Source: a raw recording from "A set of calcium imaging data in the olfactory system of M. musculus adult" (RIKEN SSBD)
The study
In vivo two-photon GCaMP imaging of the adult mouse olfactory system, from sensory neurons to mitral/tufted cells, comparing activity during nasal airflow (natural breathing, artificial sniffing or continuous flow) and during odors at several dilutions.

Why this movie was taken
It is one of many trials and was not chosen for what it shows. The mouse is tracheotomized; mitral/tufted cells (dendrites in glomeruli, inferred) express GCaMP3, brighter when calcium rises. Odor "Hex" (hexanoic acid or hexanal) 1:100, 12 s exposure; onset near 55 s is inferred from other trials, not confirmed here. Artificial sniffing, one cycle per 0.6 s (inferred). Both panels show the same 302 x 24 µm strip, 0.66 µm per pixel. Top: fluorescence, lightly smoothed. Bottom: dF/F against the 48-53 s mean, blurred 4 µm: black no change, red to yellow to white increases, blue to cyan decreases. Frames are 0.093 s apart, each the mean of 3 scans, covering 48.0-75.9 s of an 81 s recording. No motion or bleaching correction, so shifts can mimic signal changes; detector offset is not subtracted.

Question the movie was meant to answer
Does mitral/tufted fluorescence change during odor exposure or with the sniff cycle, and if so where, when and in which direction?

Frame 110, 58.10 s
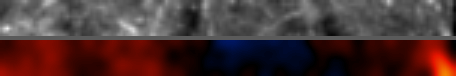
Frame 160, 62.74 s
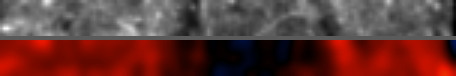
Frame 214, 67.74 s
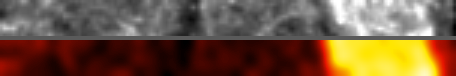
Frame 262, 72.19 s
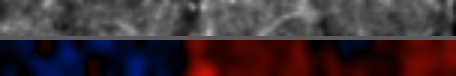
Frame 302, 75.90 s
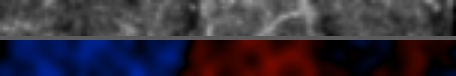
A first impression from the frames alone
The far glomerulus surges one sniff before the first territory loses its odor response. The far tufts leap from about 51% to 97% from 67.0 s and are already at full strength at 67.09 s. By the earlier measurements the first territory still peaks near 29% at 67.28 s and drops to a 13% peak only at 67.93 s. The surge therefore starts while the first territory is still driven as strongly as before. Release from inhibition carried by that territory is a poor explanation, though other unseen glomeruli could supply inhibition. A valve or flow transient, a brief concentration pulse, or very sensitive detection of falling odor would fit better. Recovery from depolarization block is possible, but block is not shown. The surge recurs 11.9-12.0 s after the far-margin jump in three repeat trials, so its timing is secure and its mechanism is inference.

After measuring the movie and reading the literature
Odor-off burst precedes a neighbor's main odor loss
In all four trials of one imaging field in a mouse's smell center, one cluster of nerve-cell branches made its biggest jump in brightness about 12 seconds after the odor response began, and a neighboring cluster had its biggest loss of odor response one sniff later, although in three of the four that neighbor was probably already weakening during the jump.

The far surge is real and repeats, but the claim that its neighbour was still fully driven does not.

What went against it comes first. In three of four trials the first territory's per-sniff rise during the surge is 12-14 points, against a plateau near 20-21 and an airflow-only rise near 13. Only the main movie, the one the first reader used, shows an intact rise (19.1). Subtracting the middle territory's trace, a harsh correction for shared brightness, leaves 54-73% of plateau in the surge sniff in all four. The neighbour thus keeps a good part of its signal, but was probably already falling.

What stands is the order. On a sniff grid set by the first odor sniff, the largest far step is in sniff 21 and the largest first-territory drop in sniff 22 in 4 of 4 trials, and in 19 of 20 grid-shifted versions. In the main movie the far tufts go from 51% at frame 205 to 84% at 208 and 96% at 212, not to full strength at 67.09 s. Recording 12 is gradual and begins one sniff early. Averaging three scans and blurring by 4 um cannot produce a one-sniff order.

Twelve seconds is 19.9 sniffs, so sniff 21 is most simply the first inhalation after valve closure. That is inferred: valve times, odor concentration and blank switches are not available. The first territory is also slow at onset, gaining 19% of its plateau in the first odor sniff and 44% by the second, so a slow fall is unsurprising, though shared brightness may exaggerate the match.

The middle territory steps up by 4.5-7 points in the same sniff in 4/4. Afterwards the first territory goes below baseline and its airflow rhythm shrinks from about 13 to 8-9 points. This resembles the known pattern of some glomeruli excited and others suppressed at odor offset. Release from inhibition is my favoured cause but is untested, and the first territory is not excluded as its source. Simple passage through low concentration fits less well: at matched first-territory levels the far signal is 4-6% at onset and 73-92% at offset, though adaptation could explain that. A flow transient is disfavoured by unchanged sniff phase but not excluded.

OFF responses and one-sniff change detection are in print. What remains new is the one-sniff order between two neighbouring glomeruli in one field, four trials, one odor. The source paper could not be reached. Decisive tests: odor sensor at the nose, blank switches, varied duration, lower dilutions, and sensory-axon imaging.

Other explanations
1) Response to a passing low or falling concentration, about 20%. For: slow ramp, surge near expected odor removal. Against: at matched first-territory fraction 0.25-0.45, far mean is 4-6% in 5 onset sniffs and 73-92% in 4 offset sniffs (4 trials). The first territory is only a rough concentration gauge; receptor adaptation or a slow odor tail could still give this. No dilution test available.
2) Relief from depolarization block, about 10%. For: surge near removal. Against: weak from the first odor sniff and a gradual climb. Not tested.
3) Valve, flow or concentration pulse, about 15%. For: locked to about 12 s; the first territory is raised early in the surge sniff in recs 12, 13 and 15, about 3-6 points; the middle territory rises too. Against: sniff phase unchanged, rim mean only +3 to +6, no first-territory peak above its range. No blank trial, so not excluded.
4) Shared brightness (neuropil, out-of-focus light) holding the first territory's peak up while its drive falls: plausible for part of the full-looking peak, about 35%; it does not make the far surge. For: common-mode result. Against: the middle rise persists while the first territory goes below baseline.
5) Motion or focus, about 3%: gap-bounded, 4/4 trials, small shifts.
6) GCaMP lag: can slow the fall and smear fractions; the main movie's fresh 19-point rise is not explained by lag, the other three rises barely exceed airflow.

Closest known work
Nearest, PMC13066794 (opened, passages read): mouse M/T glomerular dendrites, GCaMP6f, awake; ON and OFF responses anticorrelated, rebound after suppression, release of inhibition suggested. Same: OFF-excited glomeruli beside post-odor-suppressed ones. Differs: awake; no sniff-by-sniff order between neighbours in the passages read; here the far glomerulus is also ON and ramps.
PMC3578271 (opened, passages read): juxtaglomerular cells; OFF shown by varying odor duration; 2% of 91 responding glomerular regions OFF; rebound after inhibition. Differs: no per-sniff neighbour comparison in the passages read.
PMC6397952 (opened, passages read): M/T spikes register a concentration change on the next sniff. Differs: 46/49 follow the sign of change; this surge would be opposite.
PMC8059884 (opened, passages read): slow rising glutamate input, hexanoic acid example; possible basis of the ramp.
PMC8127944 (opened, passages read): includes 1 s after the plume because inhibition can cause rebound in tufted cells.
PMC11908152 (opened, no match for offset/rebound): non-monotonic concentration responses; rival 1.
Left as new: only the one-sniff order between two neighbouring glomeruli, 4 trials in one field.

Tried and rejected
No duplicate frames. Lag-one-sniff detectors were confounded by the ramp in rec 12; replaced by a fixed sniff grid, robust in 19 of 20 shifts. Common-mode subtraction went against a fully preserved first-territory response. Registration used the first territory and middle strip and is biased by their activity changes, so only large shifts are excluded. Light-spill check: middle rise similar across three sub-regions, no gradient towards the far glomerulus; diffuse out-of-plane light is not excluded. Rim decline could not be timed: slow, and adjoins the far glomerulus. Withdrawn from the earlier draft: "69-92% at partial levels" (it included near-full sniffs) and the claim that a full peak is simply expected from lag.
Processing: 3-scan averaging (93 ms) and 4 um blur cannot create a 0.6 s order between ROIs about 110 um apart centre to centre. Colour inversion is approximate above 80%. The excerpt omits the first 48 s and last 5 s, and the 24 um strip hides other glomeruli.

